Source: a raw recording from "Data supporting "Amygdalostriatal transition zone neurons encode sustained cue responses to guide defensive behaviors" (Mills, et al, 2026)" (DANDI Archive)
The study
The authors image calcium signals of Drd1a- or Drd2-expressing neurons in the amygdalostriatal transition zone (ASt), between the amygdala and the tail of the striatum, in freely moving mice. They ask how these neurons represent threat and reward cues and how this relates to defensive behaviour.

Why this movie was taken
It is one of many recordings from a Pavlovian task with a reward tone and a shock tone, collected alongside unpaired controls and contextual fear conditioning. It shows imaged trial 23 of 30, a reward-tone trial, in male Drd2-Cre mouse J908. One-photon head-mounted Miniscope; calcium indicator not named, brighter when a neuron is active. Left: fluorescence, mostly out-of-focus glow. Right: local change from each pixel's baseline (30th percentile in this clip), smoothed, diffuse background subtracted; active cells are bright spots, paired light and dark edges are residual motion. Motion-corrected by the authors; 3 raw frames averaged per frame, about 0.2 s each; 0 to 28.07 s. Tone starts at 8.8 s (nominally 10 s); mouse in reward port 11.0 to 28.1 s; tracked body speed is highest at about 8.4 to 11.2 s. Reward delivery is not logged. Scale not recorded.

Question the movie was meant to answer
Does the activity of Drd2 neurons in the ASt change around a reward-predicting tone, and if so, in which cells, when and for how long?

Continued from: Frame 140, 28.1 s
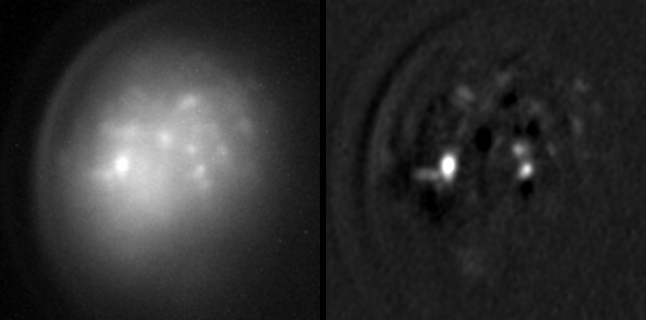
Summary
In this trial, D2 neurons of the ASt were active as a sparse, changing set, and many returned. Their calcium usually rose over about one to a few seconds, probably as spikes summed, then declined with time constants of roughly 1.5 to 4 s. Before the tone, activity passed from the first bright neuron to a neighbouring pair (about 1 s), then to lower cells and a lens-edge-side elongated source (2 to 6 s). From 6.3 s, one cell of that pair fired again with a different partner, followed by a central source (about 7.5 s). After the tone began at 8.8 s, several sources rose or faded separately. Two touching neurons handed over at port entry (11.0 s). A central neuron, probably distinct from the pre-tone one, dominated from about 13 s, peaking near 15 s. Several earlier cells then fired again, and a neuron near the lens edge rose from about 21.6 s, reaching its highest level at the end. Cortical, thalamic, amygdala and dopamine inputs could shape this turnover, but none was measured.

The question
This movie answers partly. D2 activity changes around the tone in individual cells, but new rises were not more frequent after it: about 2.4 per second before the tone and 1.7 per second in the next 3 s. Recruitment without logged stimuli also occurs in this mouse's context recording. The best candidates are three sources that each rose only once: an elongated one beside the lowest active cell (0.3 to 0.5 s after tone onset, peak about 9.5 s), one near the lens edge (peak about 10.1 s) and a neuron rising from about 9.7 s and peaking at port entry. Approach could drive all three. The cell strongest at 12.3 s started at port entry but had fired at 1.6 s and fired again at 25.4 s, so it is not cue-specific. Diffuse glow fell about 3% from 8.3 to 10.5 s, beginning before the tone; activity and focus cannot be separated. Neither response nor suppression can be assigned to the tone without many aligned trials, reward times and unpaired controls.

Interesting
1. Adjacent neurons took turns, at 3 to 5 s, 11 to 12 s and 25 to 28 s. Collateral inhibition or different inputs could explain this. I am fairly sure of the separate time courses, but not of the mechanism. Cell extraction, shuffled-time controls and paired recordings in slices would test it.

2. Neighbours changed partners. One cell rose with a first neighbour near 1 s and a second at 6.3 to 6.9 s; the first fired without it at 12.5 and 25.4 s, the second at 18.0 and 26.7 s. This speaks against fixed pairs sharing one input and fits the moment-by-moment recruitment and low single-cell reliability reported for striatal neurons (PMC11057506). Confidence is good for position, moderate for identity. Correlations across trials and two-photon imaging would help.

3. One neuron climbed from about 21.6 s to the last frames while the mouse remained in the port. This could mark consumption, waiting or spontaneous firing. I am confident in the rise but not in its cause. Lick and reward timing, rewarded versus omitted trials, and alignment to port exit would separate these.

